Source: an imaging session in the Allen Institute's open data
# Running turns VIP cells up, and one familiar picture holds them down

Halfway through this session the mouse was on the move and its pupil was 40% wider than usual. VIP interneurons are known for following movement and arousal, so they should have been busy. Yet for 46 seconds most of them fell to less than half their earlier activity, in both visual areas under the microscope. The mouse had slowed somewhat, but the main change was the photograph on the screen.

That episode reflects a rule that held across the hour. Running raised the activity of these cells severalfold, but how much it added depended on what the mouse was seeing. One of eight photographs, all known to the mouse from 50 earlier sessions, held the cells at about a third of their activity on a blank screen. The other seven excited many of them with each flash. That is a second surprise, because familiar pictures are reported to suppress most VIP cells.

## The circuit and the experiment

VIP cells are inhibitory neurons named for vasoactive intestinal peptide. Other work has shown that they mainly inhibit somatostatin (SST) interneurons, which in turn inhibit the dendrites of excitatory pyramidal cells. Active VIP cells can therefore release a brake on the local circuit. SST cells inhibit VIP cells in return, so the two types compete. In darkness locomotion favours the VIP side, but during vision it can boost either type, depending on the size of the stimulus (Dipoppa and colleagues, Neuron, 2018).

Here calcium signals were recorded, about 11 times a second, from 94 VIP cells in a six-month-old male mouse. Of these, 55 lay in primary visual cortex (V1), 77 to 221 µm deep, and 39 in the neighbouring lateromedial area (LM), 148 to 286 µm deep. A photograph flashed for a quarter of a second every 0.75 s, and the mouse earned water by licking when a run of one picture gave way to another. Occasionally a flash was left out. Five minutes of grey screen came before and after the task, and ten showings of a 30-second film ended the session.

This mouse was impatient. For the first 38 minutes it licked about every 3 s, cancelling 95% of trials, so that one picture often repeated for a long time. It caught 28 of the 31 changes tested in that period, but only 11 of 53 in the last ten minutes. With speed averaged over about 3 s, it was still (under 1 cm/s) for 23% of flashes, ran (over 5 cm/s) for 14%, and shuffled for the rest.

Activity is given as fluorescence above each cell's quiet baseline, in units of that cell's standard deviation (SD) over the task. Numbers come from this one session unless another source is named.

## 1. Familiar pictures excite most of the cells

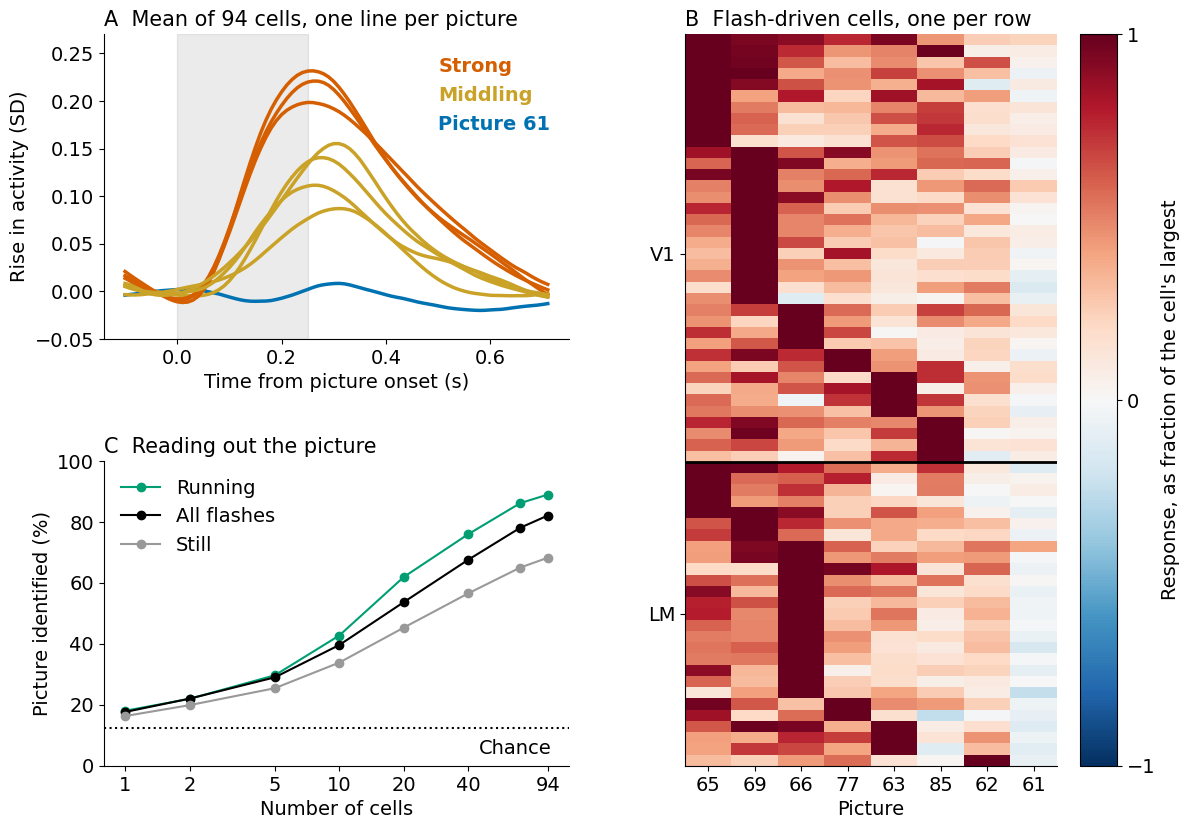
Flashes excited 65 of the 94 cells, 69% in each area, with examples at every depth (panels A and B). For the most effective pictures the signal was halfway up 0.13 s after onset and peaked at 0.25 s. A typical driven cell brightened by about 13% for its best picture. Only eight cells dipped after the flash, and two of those have doubtful signals.

The responses were visual. They vanished when a flash was omitted, and 60 cells still showed them on flashes with no licking nearby. They were about five times larger in cell bodies than in the surrounding tissue. Many were small, however: judged only on sharp, spike-like calcium events, about 30 cells were driven. Responses to the most effective pictures also shrank by about a third in the last 22 minutes of the task.

The cells largely agreed on which pictures they preferred. Three "strong" pictures, numbered 65, 66 and 69 in the Allen set, each drove 50 to 59 cells and were the favourites of 49 of the 65. Four middling pictures drove 14 to 34 cells each. Picture 61 drove none consistently. V1 and LM had similar preferences (correlation 0.79), although V1 cells most often favoured picture 69 and LM cells picture 66.

In the same task, Garrett and colleagues (eLife, 2020) found that familiar pictures suppressed 60% of VIP cells, whereas novel ones drove them. Their criterion differed, but in timing this mouse's cells resemble their novel case. Familiarity evidently need not abolish the flash response. In one respect the older account holds: averaged over flashes and gaps, even the strong pictures left a still mouse's cells no more active than a grey screen did (0.39 against 0.44 SD). A likely explanation is that each flash brings quick excitation from nearby pyramidal cells together with longer-lasting inhibition.

## 2. The picture sets how much running adds

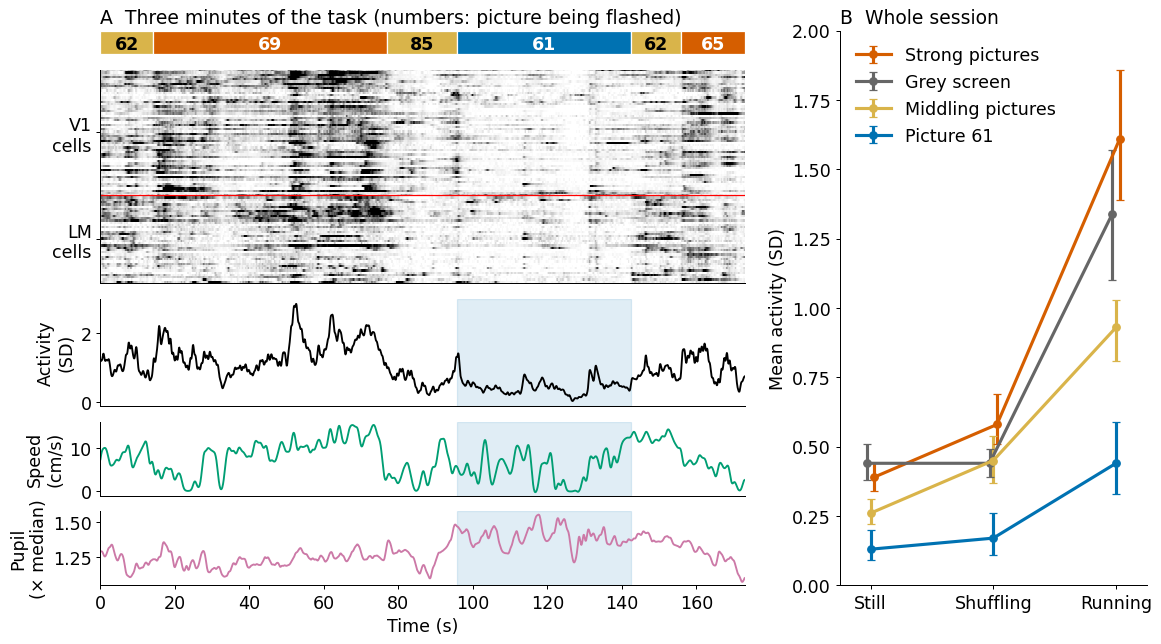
Panel A shows the opening episode, with darker shading for more activity. Panel B shows the whole session, with 95% intervals. From stillness to running, mean activity rose from 0.39 to 1.61 SD with the strong pictures, from 0.26 to 0.93 with the middling ones and from 0.13 to 0.44 with picture 61. On the grey screen, where the mouse had only three long bouts of running, it rose from 0.44 to 1.34. A mouse running in front of picture 61 thus had VIP cells no more active than a mouse sitting still before a blank screen.

Running added about 1.2 SD with the strong pictures but only 0.3 SD with picture 61. Each rise is three- to fourfold, but such ratios depend on where the quiet baseline is drawn. Judged on sharp calcium events, the rise was about tenfold with strong pictures and fourfold with picture 61.

Running also roughly tripled the brief response to strong pictures, enlarging it in 63 of the 65 driven cells. V1 and LM rose and fell together from flash to flash (correlation 0.86).

Differences in arousal do not explain the gap between pictures. At speeds of 5 to 10 cm/s, with nearly identical pupil sizes, activity was 1.37 SD for strong pictures, 1.01 for grey and 0.40 for picture 61. That picture held 84 of the 94 cells below their grey-screen level. Most of the running in front of it came from just two episodes, but the same suppression appeared in 82 cells when the mouse was still.

Behavioural state was nonetheless the larger influence. Running and pupil together predicted 39% of the variation in population activity on held-out runs of pictures, and the picture alone only 2%. Adding the two gave 51%, and letting the picture scale the effect of state gave 58%. Gaze direction and elapsed time predicted almost nothing, and brain movement about a tenth.

Why this picture? Millman and colleagues (eLife, 2020) showed that VIP cells in V1 prefer low-contrast gratings and are often suppressed by high contrast, which favours SST cells. My guess is that picture 61 is especially good at recruiting SST cells in these patches of cortex. VIP cells held well below their firing threshold would then respond less to the same arousal input. Neither SST activity nor the pictures themselves were available to test that. Whatever the cause, the arousal signal that VIP cells pass on has already been weighted by the scene.

## 3. A few dozen cells identify the picture

Beneath their shared preferences, individual cells had tastes of their own. Of the 65 driven cells, 56 distinguished among pictures, and their preferences repeated across separate runs (median correlation 0.87).

Activity after one flash in a run identified the picture 40% of the time from ten randomly chosen cells, 54% from twenty, 68% from forty and 82% from all 94 (first figure, panel C). Chance is 12.5%, and these scores come from held-out runs. Accuracy was 89% during running and 68% during stillness. The population average alone managed 18%, so the information lay in which cells were active.

Much of it lay in levels sustained across flashes, since the brief rise alone gave 52%. Those levels lagged behind the screen, perhaps partly because calcium signals decay slowly. On the first flash after a change they named the new picture only about 30% of the time, and the old one about half the time.

Running itself took fewer cells to read. One cell told running from not running with 68% accuracy on average, ten cells 83% and all cells 90%, against a chance level of 50%.

These cells thus carry a widely shared signal about state and a more distributed one about the scene. Each probably inherits its visual bias from the particular excitatory cells that contact it. If so, different pictures would loosen inhibition in different parts of the local circuit.

## 4. The surge after a reward depends on the picture

The first flash of a new picture drew a response 46% larger than its fourth to ninth flashes did. The advantage was also present when the mouse missed the change, which suggests ordinary adaptation to repeats.

A slower surge often followed, and it could pass for a reward signal. After 33 rewarded changes to a strong picture, activity climbed from 0.46 to 0.95 SD over the next 2 to 6 s. In all 14 such runs that lasted long enough, it subsided over about half a minute as the pupil narrowed. But after ten rewarded changes to picture 61, activity fell, from 0.48 to 0.28 SD. The pupil widened by 6 to 7% in both cases. Unrewarded changes to strong pictures reached almost the same level as rewarded ones, 0.86 SD. With picture, prior activity and time in the session allowed for, reward added 0.00 SD, with a standard error of 0.08.

Szadai and colleagues (eLife, 2022) found that reward recruits most VIP cells across the cortex during early learning of a sound task. No such general signal stood out in this long-trained mouse. It may fade once water is fully expected, or it may act through the same arousal input that the picture scales. The comparison is imperfect, because most misses came late in the session.

## 5. Omissions recruit a minority that prefers a blank screen

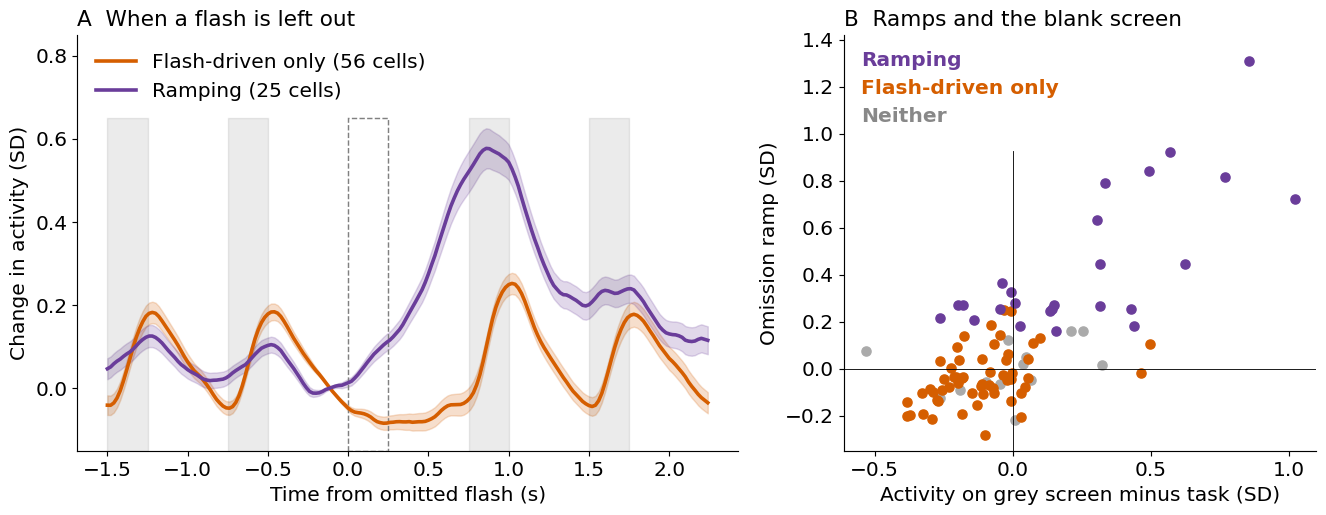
Across 142 omissions, 25 cells ramped upward through the lengthened gap, peaking about 0.1 s after the next picture arrived (panel A, where grey bars mark flashes). Garrett and colleagues described such ramps with familiar pictures. Here only seven cells rose by more than 0.5 SD. Running speed and pupil size barely changed over that interval. Ramping cells made up 36% of the LM sample and 20% of the V1 sample, a difference too small to trust with these numbers.

They were largely different cells from the flash-driven majority. Only nine belonged to both groups, whereas all six cells with a trustworthy dip after flashes ramped. The size of a cell's ramp went with its preference for minutes of plain grey screen over the task (rank correlation 0.60, panel B). Of the 25 ramping cells, 18 were more active on grey, compared with 16 of the other 69. Like the flash responses, ramps were larger during running (0.69 against 0.40 SD when still).

The simplest reading is that the stream of flashes holds these cells down, even those that each flash briefly excites, and an omission gives them time to recover. This fits electrical recordings in the same task, in which firing in visual cortex ramped through the missing flash without any break (Science Advances, 2025). The ramps did overshoot the cells' average grey-screen level (1.04 against 0.81 SD), but the mouse moved more during the task. When it was still, they only reached that level, about 0.7 SD. Any rebound or signal of expectation therefore appears to be small.

## 6. The cells give little advance notice of a lick

Around 743 unrewarded bouts of licking, activity sagged from 0.58 SD two seconds beforehand to 0.50 SD in the last second, then recovered to 0.59 SD. It was higher after the lick than before in 63 cells and lower in one. This followed the mouse's routine of pausing, licking and stepping forward, in which its speed went from about 2 to 4.5 cm/s.

Activity before a flash did predict whether the mouse would lick at it, scoring 0.68 on a scale where 0.5 is chance and 1 is perfect. But timing alone, chiefly the time since the last lick, scored 0.73. Timing, movement, pupil and picture together scored 0.76, and the cells raised that only to 0.77. The brain also shifted by a few micrometres with each bout, and its movement alone predicted the next lick with a score above 0.7. The cells thus showed no preparatory signal that could be told apart from the mouse's routine.

In the last 22 minutes, when hits and misses were mixed, mean activity before a change did not separate the 39 hits from the 57 misses (score 0.49). Over the session, the mouse caught changes away from picture 61, which arrived while the cells were held down, about as often as changes away from strong pictures (8 of 15 against 24 of 47). The overall level of VIP activity therefore followed the animal's movements and showed no link to its success, although so few trials could hide a modest one.

## 7. The film reaches the cells that the flashes missed

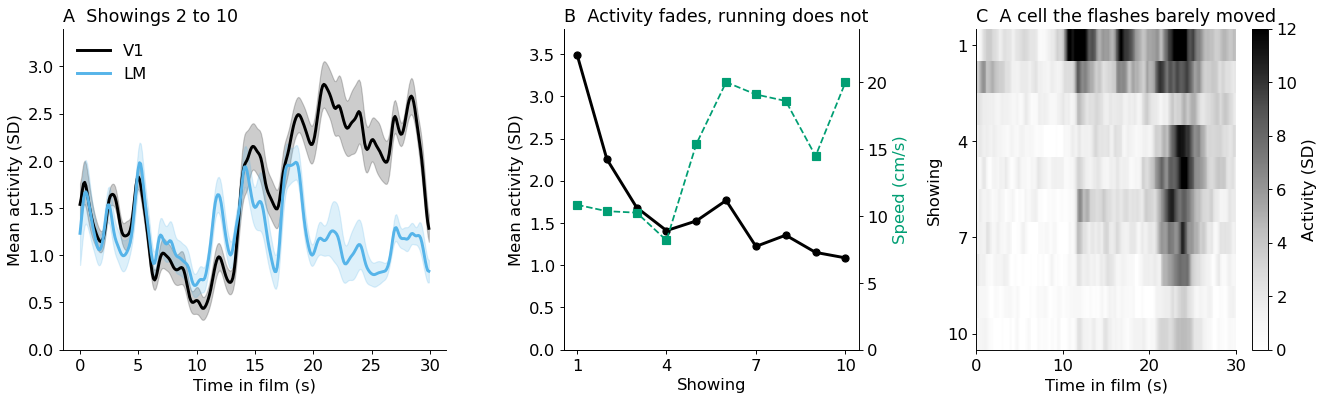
Thirteen cells, including the two with doubtful signals, were neither excited by flashes nor ramped at omissions. They were not blind. Nine still varied with the picture being shown, and all thirteen followed the film. One was the most repeatable film cell of all, with a correlation of 0.74 between showings (panel C). In total, 93 of the 94 cells were locked to the film (median correlation 0.39). Twenty cells identified which of its 30 seconds was playing 53% of the time, and all cells together 82%.

The mouse ran almost throughout the film, which provides an independent test of whether the scene governs these cells during running. It does. After the first showing, V1 cells averaged 0.76 SD from 6.5 to 13 s and 2.22 SD from 14 s onward, at nearly equal speeds of 16 and 15 cm/s (panel A). LM parted company with V1 over the last ten seconds, perhaps because the two patches viewed different parts of the screen.

The first showing was exceptional. It was the strongest for 78 cells, and mean activity fell from 3.5 SD to 1.4 by the fourth showing and 1.1 by the tenth (panel B). Between first and last, running speed nearly doubled and the pupil narrowed by only 6%. Something that fades over a minute or two therefore drives these cells beyond what speed reveals. It could be visual adaptation, or a burst of neuromodulator release when the scene abruptly comes alive. The film began only once, so the session cannot tell which.

## What this adds up to

In this mouse, upper-layer VIP cells of V1 and LM rose with running and arousal, and the scene set how far they rose. Most were excited by long-familiar pictures, a quarter rose when the pictures paused, and one picture held nearly all of them down. If their output loosens SST inhibition, as other work indicates, then running should release the cortex much more for some scenes than for others. That consequence is a prediction, since neither SST nor pyramidal cells were recorded. Whether the widespread response to familiar pictures reflects this animal's impulsive habits, the parts of the visual field sampled, or plain individual variation will take other mice to settle.

